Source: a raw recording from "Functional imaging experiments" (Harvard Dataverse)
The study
Two-photon imaging of one mushroom body output neuron type (MBON03, MBON04 or MBON22) per fly in 27 tethered adult Drosophila, in five 5-minute trials: alone, before, during, and 1 h and 2 h after a second fly enters the arena. Housing (single or group) is inferred from file labels.

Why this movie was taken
It is trial 2 of 5 for one female, apparently single-housed, head-fixed on an air-supported ball; the second fly is in a waiting room, out of sight. The fly's own "alone" trial is the control. Neurites of MBON04 (MBON-beta'2mp-bilateral) express both markers. Three panels show one field: top, green, GCaMP6s (calcium); middle, GCaMP6s dF/F, black (0 or less) to pale yellow (2 or more), F0 being each pixel's 20th percentile, with dim pixels damped; bottom, magenta, tdTomato, a calcium-insensitive structural marker. Single plane, 0.311 µm/pixel, orientation unknown; 300 frames 1.00 s apart, each a mean of 8 raw frames, aligned on tdTomato and smoothed; exposed edges are filled by reflection. No timed stimulus; walking is not shown. Focal drift, deformation and bleaching are uncorrected, so changes shared with tdTomato may not be calcium. The authors excluded the first minute because scanning onset appeared to affect fluorescence. Brightness is not comparable between movies.

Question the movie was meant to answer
What, if anything, does calcium in MBON04 neurites do over five minutes in this condition, and is any change independent of tdTomato?

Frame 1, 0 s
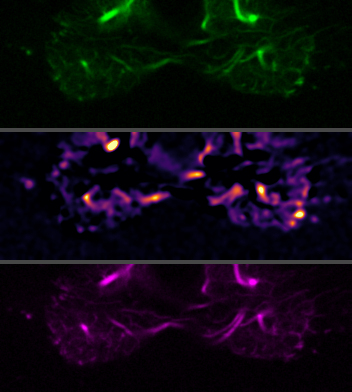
MBON04 is a mushroom body output neuron type with one cell per hemisphere. In other work, each cell's sparse dendrites collect Kenyon cell input in the β'2mp compartment, where dopamine can change synaptic strength, and its dense axons spread to both sides of the protocerebrum [PMC4273437], where it is thought to release glutamate. Here two roughly mirrored territories of fine, mesh-like branches are joined by thicker neurites converging on the midline; one plane cannot tell dendrite from axon, and each territory may hold branches of both cells. Spikes and synaptic input open calcium channels, and GCaMP6s reports the resulting calcium over about a second or more, while tdTomato shows how much neurite lies in the plane. The trial asks whether a female, probably housed alone, changes MBON04 activity before any visible company arrives; only her "alone" trial can tie a change to this condition.

At the start, resting GCaMP6s follows the tdTomato anatomy, brightest in the thick neurites and faint in the mesh. The dF/F is high on short neurite segments on both sides and at the midline, yet at or below baseline in neighbouring stretches. A calcium rise shared across the arbor should be more continuous, so this patchiness probably owes much to neurites sitting slightly differently in the plane than later, and scanning onset may add to it. Local calcium remains possible, but activity cannot yet be judged.

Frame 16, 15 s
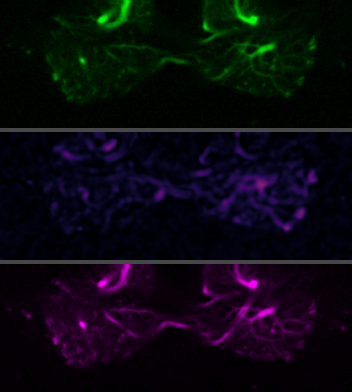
MBON04's GCaMP6s falls in this interval, beginning before the brain moves, so two separate things are happening. GCaMP6s in the mesh climbs slightly over the first second, then drops by about 20% from 1 to 11 s in both territories, while tdTomato shows nearly the same anatomy and dims only about 5%. A fall in calcium would explain this, perhaps as a response to the scanning laser wears off. Similar early falls open this fly's other trials, so scanning onset, acting on the fly or on the indicator itself, is a likelier cause than the waiting condition.

Between about 12 and 15 s the brain moves and carries a different depth of the arbor into the plane. The patchy dF/F, which had largely persisted for 10 s, fades as tdTomato reveals anatomy absent before: a thick neurite curving into a hook beside the midline, a stout branch in the opposite territory and fine loops around it. GCaMP6s gains the same branches. Calcium cannot redraw tdTomato, so the bright patches were mostly displacement, laid over the slower GCaMP6s decline. The fly moving, or tissue settling, could shift the brain; neither is shown.

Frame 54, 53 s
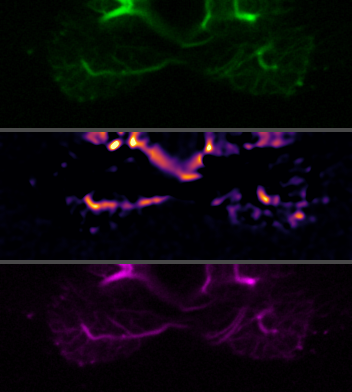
The brain is shifting again, and MBON04 still gives no calcium change that can be separated from this motion. Up to about 47 s the arbor alternates between two slightly different positions: the low, even dF/F pattern returns at 21 and 34 s, while at 28, 40 and 47 s the same hook beside the midline and a few short segments rise together, with tdTomato in the hook strengthening too. Such exact repeats point to reversible displacement more than one-way settling, perhaps from the fly's own movements or fluid pumping, neither of which is shown.

By 53 s a larger jump brings in different anatomy: a V-shaped neurite crossing the midline and a long, thick branch in one territory. Both are also plain in tdTomato, so their high dF/F mainly reports neurite entering the plane, while the mesh dims in both markers as its former branches leave. A calcium rise could be hidden beneath this, but cannot be distinguished here, and the excluded first minute is not over.

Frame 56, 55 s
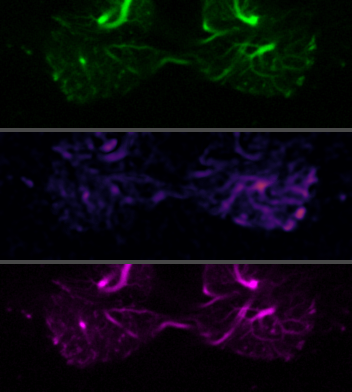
The brain springs back, returning MBON04 to roughly its earlier depth, and the high dF/F at 53 s goes with the displaced anatomy. The midline V is nearly gone within a second and the long branch leaves one territory in both GCaMP6s and tdTomato, while the hooked neurite, fine loops and stout branch return. This quick recovery supports reversible displacement, perhaps from a movement by the fly, which is not shown.

By 55 s, a weaker dF/F rise follows connected branches and mesh, clearly stronger in the territory holding the stout branch. This continuity is closer to what a real calcium rise would give, and GCaMP6s in that mesh looks relatively stronger than tdTomato, so a modest rise there is possible. However, the stout branch brightens in tdTomato as well, and residual tilt could favour one side. One frame just after a jump is only a candidate; it would gain weight if dF/F persisted or decayed smoothly while tdTomato stayed steady.

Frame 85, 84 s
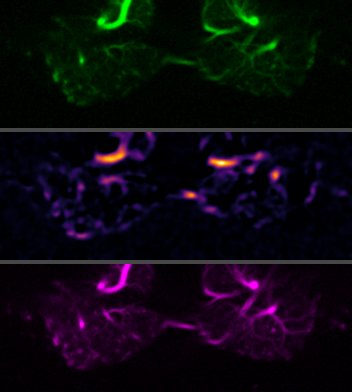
MBON04 probably carries a modest calcium rise here, the first in this trial that separates from tdTomato. From 55 to 65 s, dF/F persists and becomes more diffuse through the mesh of the territory with the stout branch, with a weaker rise across the midline and opposite territory, while tdTomato barely changes. By 74 s tdTomato shows nearly the same anatomy, yet the mesh has faded. Similarly, at 70 and 79 s the same short segments mark a similar displaced position, but only at 70 s is the mesh raised. This strengthens the candidate seen at 55 s, although slight tilt could still exaggerate the asymmetry.

Lasting at least 15 s, the rise probably reflects sustained input or firing rather than one brief burst; its trigger is unknown. It followed the 53 s jump, so a link to movement is possible.

At 84 s the brain shifts again: intense dF/F sits on the hook, midline neurite and other short segments whose tdTomato outlines also change, while nearby mesh stays low, so displacement explains this better.

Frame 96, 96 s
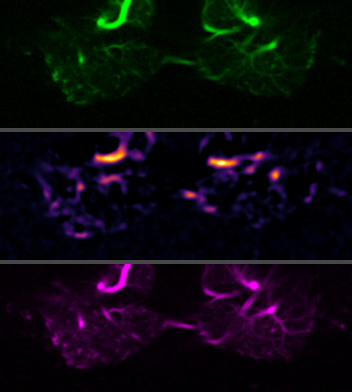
MBON04 shows no new calcium rise here; the brain leaves the displaced position seen at 84 s and then returns to it. The dF/F on the hook, midline neurite and other short segments weakens by 86 s and is nearly gone at 88 to 90 s, while tdTomato in the curved part of the hook also dims. By 91 s both begin to recover, and dF/F on the same segments strengthens to 96 s. A burst of firing could not explain the matching change in tdTomato, and the repeated pattern again favours reversible displacement. Its cause, perhaps the fly moving, is not shown.

The 84 and 96 s frames make a useful pair, because tdTomato shows nearly the same anatomy in both. GCaMP6s in the mesh of each territory agrees to within about 2%, so calcium probably sits at the same low resting level at both times, with intense dF/F on the thick segments in both. The excluded first minute is over, so scanning onset is an unlikely cause of this switching.

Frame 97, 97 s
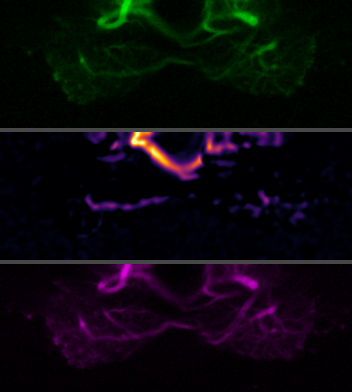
MBON04 is displaced again within one second, into a position related to that at 53 s; calcium is not needed to explain the change. The V-shaped neurite crossing the midline reappears with intense dF/F, and the long branch joins the midline neurite to a short thick segment in the hook's territory. Both are plain in tdTomato, and because this depth is rarely sampled, their F0 is low and dF/F is inflated. The match to 53 s is incomplete: the hook, now opened into a loop, and the stout branch remain visible in tdTomato, dimmed beside the V, so either the brain was out of place for only part of this second or it tilted differently. The mesh dims in both markers and falls to or below baseline.

These connecting neurites probably carry signals between hemispheres, fitting the bilateral arbor. That the V returns after 44 s strengthens reversible displacement, perhaps from the fly moving. The 53 s jump accompanied the start of the probable calcium rise, so this one offers a test: if movement and activity are linked, the mesh should brighten again once the brain returns.

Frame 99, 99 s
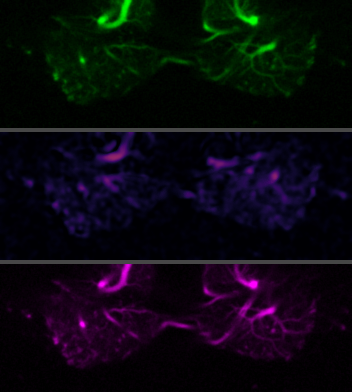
MBON04 shows a modest, widespread dF/F rise as the brain returns, which is what the test set at 97 s predicted if movement and activity are linked. Most of the return takes one second: by 98 s the midline V and the long branch in the hook's territory have left the plane in both markers, so their high dF/F went with displaced anatomy. At 98 s the remaining dF/F still marks separate neurite segments, but by 99 s it is more diffuse, covering the mesh of both territories and slightly stronger around the stout branch.

That spread resembles 55 s, and a shared input or firing throughout the bilateral neuron could produce it. However, tdTomato also sharpens and strengthens after 97 s, and a few branches are still changing at 99 s, so the plane is still settling. Two such sequences make a link to movement more plausible without proving it. The rise must outlast the settling, with tdTomato steady, to count as calcium.

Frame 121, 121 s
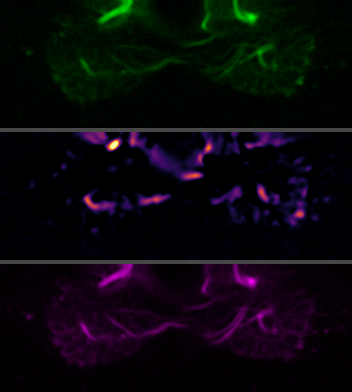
MBON04 probably did carry a second modest calcium rise after the 97 s jump. Relative to tdTomato, the mesh of both territories stays raised from 98 s and even creeps upward to about 106 to 108 s, peaking some 15 to 25% above its level before the jump, then falls to near baseline by 112 s. It thus outlasts the settling. The brain is still switching between two nearby positions, but tdTomato shows nearly the same anatomy at 103 and 114 s, and again at 106 and 110 s, and within each pair the mesh is higher at the earlier time. Tissue relaxing after a jump should decline steadily from the start, so a plateau that climbs and then drops fits calcium better, probably about 12 s of input or firing shared across the arbor. Two rises with two large jumps strengthen a link to movement without showing its cause.

Between 117 and 121 s a third, weaker jump occurs. The midline V and long branch return in both markers, with much of the mesh below baseline, so this dF/F again mainly reports displacement. The mesh after the return will be the next test.

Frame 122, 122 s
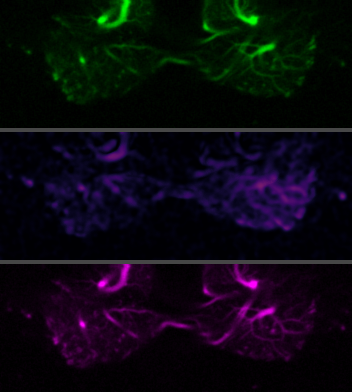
MBON04 again shows a modest, widespread dF/F rise as the brain springs back, so the third test initially goes the way the first two did. Within one second the midline V and long branch leave the plane in both markers, and the hook, stout branch and fine loops return. The intense, broken dF/F on displaced neurites gives way to a weaker rise through the mesh of both territories, again strongest around the stout branch.

If this is calcium, the input or firing probably began during the displacement, when much of the mesh was out of plane and its onset was hidden; GCaMP6s would then already be raised on return. That would fit activity accompanying a movement by the fly, which is not shown. However, tdTomato also sharpens and strengthens, and a brain that relaxes through the same depth after every jump could repeat this pattern too. Slow fading against steady tdTomato would again favour calcium.

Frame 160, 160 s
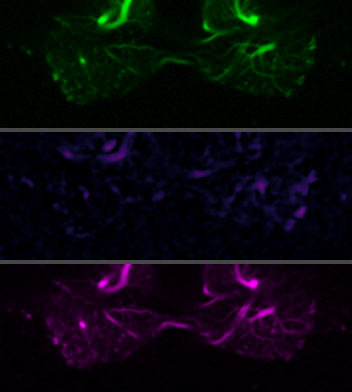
MBON04 probably carries a third modest calcium rise after a large jump, and this one passes the test set at 122 s. The mesh keeps brightening after the brain is back: relative to tdTomato it climbs until about 125 s, reaching roughly 40% above its earlier level around the stout branch and 25% in the opposite territory. It holds to about 132 s, has lost half of the rise by 135 s and is near baseline by 140 s. At 135 and 154 s tdTomato shows nearly the same branches, yet the mesh is about 15% dimmer at the later time; GCaMP6s is likewise dimmer at 160 than at 122 s with little change in tdTomato. Relaxing tissue would not first brighten the mesh for three more seconds, so sustained input or firing, followed by calcium clearance, explains this better.

At 141 s intense dF/F on the hook and short segments comes with altered tdTomato outlines, so it again mainly reports displacement, easing by 147 s. No comparable mesh rise follows. Relaxation after any displacement therefore looks less likely; the calcium rises seem tied to the larger jumps, perhaps through stronger movements by the fly. The faint mesh signal at 160 s is too small to call.

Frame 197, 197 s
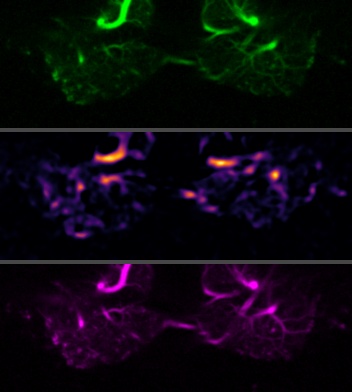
MBON04 probably carries a fourth modest calcium rise, starting abruptly between 160 and 161 s. GCaMP6s in the mesh of both territories brightens by about 15% within that second, more than the small tdTomato change, and relative to tdTomato it peaks at about 170 s, some 40% above baseline around the stout branch and 25% on the other side. It loses half of this by 182 s and is near baseline by 191 s, with tdTomato showing nearly the same branches at 179 and 191 s. About 20 s of sustained input or firing, followed by calcium clearance, would fit. The brain shifts between its usual positions around the onset, but the midline V does not appear, and even a jump lasting a fraction of a second should leave a trace of it. The tie to larger jumps proposed at 160 s is therefore weaker: such jumps are not required.

Motion interrupts this rise. At 172 s the curved part of the hook dims in tdTomato, so the intense segments there mainly report displacement. At 185 and 197 s the brain reaches another position twice: the hook strengthens, the midline neurite straightens and a small loop enters the hook's territory, in both markers. Between these, at 191 s, dF/F is low, so the intense segments at 197 s are not a sustained calcium rise.

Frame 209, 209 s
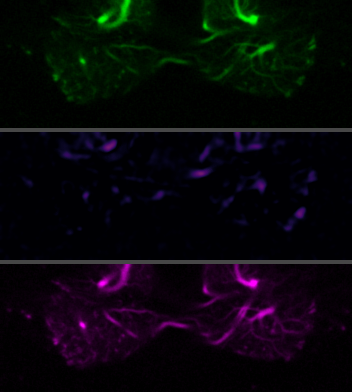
MBON04 shows no clear new calcium rise; the brain moves out of the position seen at 197 s, drifts back and leaves again. By 199 s the hook and short segments lose most of their dF/F as the curve of the hook dims in tdTomato. They recover partly at 201 to 203 s and fully by 205 s, still bright at 207 s, with tdTomato in the hook following. These in-between steps show that displacement is graded, not simply a switch between fixed positions. By 209 s the hook's curve has dimmed again, the midline neurite arches, and straighter branches replace the small loop in both markers, so the fall in dF/F need not mean reduced firing.

The best calcium comparison is 197 with 205 s, where tdTomato anatomy nearly matches. The thick segments agree, but the mesh around the stout branch is slightly weaker at 205 s. A small calcium decline is possible, but residual tilt could explain it. Repeated movement without an obvious mesh rise further weakens any simple link between displacement and activity.

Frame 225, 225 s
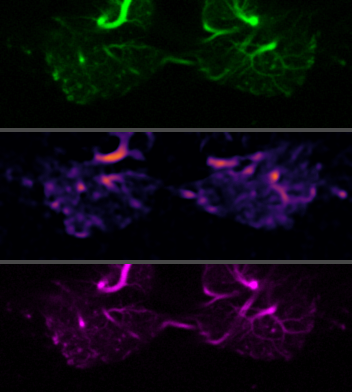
MBON04 probably begins a fifth calcium rise between 223 and 224 s, and this is the best-separated onset so far. At 214, 222 and 223 s the brain is in one displaced position, with high dF/F on the curve of the hook and on short segments while the mesh stays low. At 224 s it slips for about a second into another of its usual positions, and the mesh is already brighter there although its tdTomato dims. By 225 s tdTomato shows nearly the same anatomy as at 222 s, yet GCaMP6s in the mesh is about 17% higher in the hook's territory and 30% higher around the stout branch, including a fine branch below the stout one. One short segment near the midline weakens meanwhile, so a simple repeat or deepening of the displacement does not fit.

Input or firing shared across the bilateral arbor would explain so broad a rise within 1 to 2 s, a plausible speed for GCaMP6s. No midline V appears. The shift at 224 s means that a movement could accompany the onset, but the low mesh at 214 and 222 s shows that the displaced position alone does not produce the signal. Slow fading against steady tdTomato would strengthen this.

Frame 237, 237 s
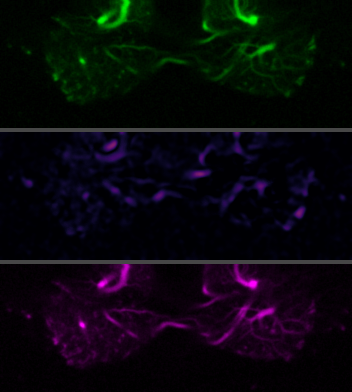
MBON04's fifth calcium rise peaks and mostly fades here, earlier in one territory than in the other. Relative to tdTomato, the mesh around the stout branch peaks at about 226 s and has lost half of its rise by 233 s, whereas the hook's territory goes on climbing to 228 s and reaches half only at about 236 s. The midline neurite joining them peaks later still, near 231 s. At 225 and 236 s tdTomato is almost identical, and GCaMP6s has fallen by about 19% around the stout branch but only 7% in the hook's territory. One shared burst would be expected to end together, so the two sides may differ in input or clearance, or the two MBON04 cells may contribute unequally; a small change in tilt cannot be wholly excluded.

At 233 s thick segments and the hook again have high dF/F, matching or exceeding 225 s, yet the mesh around the stout branch has dropped. Since displacement raises those segments while the mesh falls, the two signals separate: segments mainly report position, mesh probably reports calcium. By 237 s the hook's curve dims and the midline neurite arches in both markers, much as at 209 s. At that shared position the mesh is still about 10 to 15% brighter than it was then, so the rise is not over.

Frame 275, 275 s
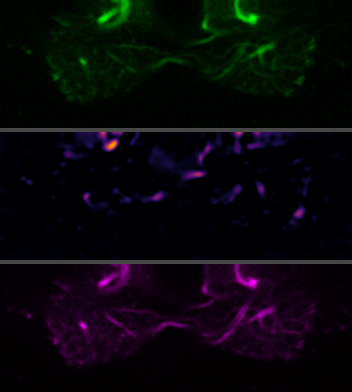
MBON04 settles to a low calcium level here, with no new mesh-wide rise, although the brain makes some of its largest moves of the trial. The tail of the fifth rise is gone by about 250 s: tdTomato shows nearly the same anatomy at 237 and 250 s, and again at 243 and 269 s, and within each pair the mesh of both territories is about 10 to 15% dimmer at the later time, with only 3 to 4% lost from tdTomato. Less input or firing, followed by calcium clearance, would fit; bleaching is probably too slow for the drop by 250 s.

At 258 to 259 s the midline V comes back in both markers, and at 264 and 274 s the hook's curve dims in tdTomato while short segments flare in dF/F. All three are displacement, and after each one the mesh returns at or near baseline. This is the clearest counterexample to a fixed link: a jump that brings the V into view does not itself raise the mesh, nor does the tissue's relaxation after it. If the calcium rises go with movements by the fly, only some movements, or some states of the circuit, are accompanied by them.

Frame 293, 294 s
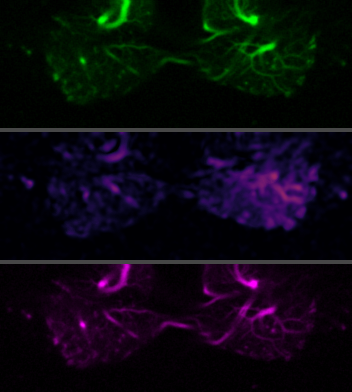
MBON04 begins a sixth probable calcium rise between 290 and 292 s, the largest of the trial around the stout branch. From 275 to 289 s the brain alternates between positions, including another displacement at about 284 s, and the mesh stays near baseline throughout. By 294 s tdTomato in the mesh is within about 5% of its level at 278, 281 and 288 s, yet GCaMP6s is some 50% higher around the stout branch and its fine loops and 20% higher in the hook's territory, so displacement alone explains this poorly. Relative to tdTomato the thick stout branch brightens about as much as the mesh around it, the midline neurite less and later, and the hook little. The rise therefore differs by place more than by branch thickness, as unequal input or contributions from the two MBON04 cells could produce; tilt may add to it.

At 291 s the midline V reappears in both markers just as the rise starts. tdTomato there closely matches the jump at 259 s, which no rise followed, so the same displacement can occur with or without calcium. This keeps a link to movement possible but not obligatory. The decay remains untested.

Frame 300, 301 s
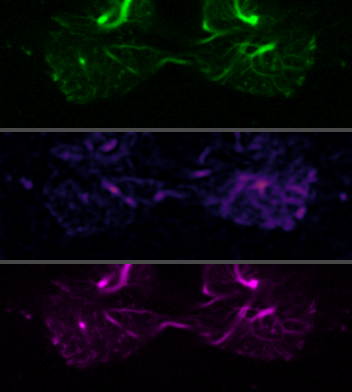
MBON04's sixth calcium rise holds for most of the remaining recording and has only begun to fade when it ends. Relative to tdTomato, the mesh around the stout branch stays level from 294 to about 297 s, while the opposite territory and midline neurite are still climbing; both meshes then slip back a little by 301 s. Compared with 288 s, GCaMP6s at 301 s remains about a third higher around the stout branch and 15% higher on the other side, although tdTomato is slightly lower. The opposite mesh looks close to baseline in dF/F partly because bleaching has lowered both markers since the brighter minutes that help set F0. Input or firing lasting at least several seconds would fit; its full decay is not seen.

From 295 to 299 s, short segments, including the oblique neurite beside the stout branch, gain dF/F while the mesh breaks into gaps, and by 301 s the segments weaken and the mesh looks more even. This is probably a small displacement laid over the plateau.

Over five minutes, after an early fall probably linked to scanning onset, MBON04 made about six modest calcium rises separable from tdTomato, amid larger motion signals. Their link to movement remains unsettled, and only this female's "alone" trial could tie them to the waiting condition.

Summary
MBON04, one cell per hemisphere, collects Kenyon cell input through sparse dendrites in the β'2mp compartment and sends dense axons to both sides of the protocerebrum [PMC4273437]. Input and spikes admit calcium, which GCaMP6s reports with a lag; tdTomato reports which neurites lie in the plane.

Two things dominate the first minute. Mesh GCaMP6s fell about 20% from 1 to 11 s while tdTomato hardly changed, probably a scanning-onset effect because similar falls open this fly's other trials. The brain then moved among recurring positions, and jumps at 53, 97, 121, 259 and 291 s brought a midline-crossing V into view. Most intense dF/F on thick segments followed such shifts.

Against this motion, MBON04 probably made six modest calcium rises, at about 53 to 71, 97 to 110, 121 to 135, 160 to 182, 224 to 236 and from 291 s to the end. Relative to tdTomato they reached about 25 to 50% around the stout branch and 15 to 35% opposite. Completed rises lasted about 10 to 20 s, far longer than GCaMP6s takes to release calcium [PMC5138832], so they imply sustained input or firing. Both markers bleached slowly; relative to tdTomato, GCaMP6s returned between rises to a similar level, with no clear lasting trend.

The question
The movie answers partly. MBON04 calcium probably rose repeatedly, independently of tdTomato. The clearest evidence is 222 to 225 s, where the mesh brightens 17 to 30% at nearly the same tdTomato anatomy; the climb from 122 to 125 s, the 160 to 161 s onset and the 291 to 294 s rise support it. At 53, 84, 97 and 259 s dF/F mainly reports displacement. The first rise falls partly in the excluded minute. Nothing ties the rises to waiting: by one measure they begin 5 times after the first minute here and 8 times in this female's "alone" trial, at broadly similar sizes. One fly cannot show whether fewer is meaningful.

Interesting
First, MBON04's branches do not rise equally. Relative to tdTomato, the thick stout branch rises about as much as the mesh around it, the midline neurite less and usually later, and the hook little. Location, such as input sites or distance from them, therefore explains the pattern better than branch thickness. Confidence is moderate, since out-of-focus mesh and saturation in the hook may contribute. Volumetric imaging of GCaMP6s/tdTomato per branch would test it.

Second, the two territories can differ. Most rises were larger around the stout branch, but the fifth ended sooner there: from 225 to 236 s, with almost identical tdTomato, GCaMP6s fell 19% there and 7% opposite. The two MBON04 cells may receive unequal input; tilt is a weaker alternative. Confidence is low to moderate. Imaging the two cells separately, in volume, would test it.

Third, four of the five V jumps came with a rise and the one at 259 s did not, while the rises at 160 and 224 s began with smaller shifts. In other flies, glutamatergic neurons across most brain regions become more active during walking [PMC10168698], so MBON04 may receive movement or arousal input on some occasions. Confidence is low to moderate; in the trial with the second fly just let in, many rises began with little brain motion. Aligning ball and leg recordings with depth-corrected calcium would test it.

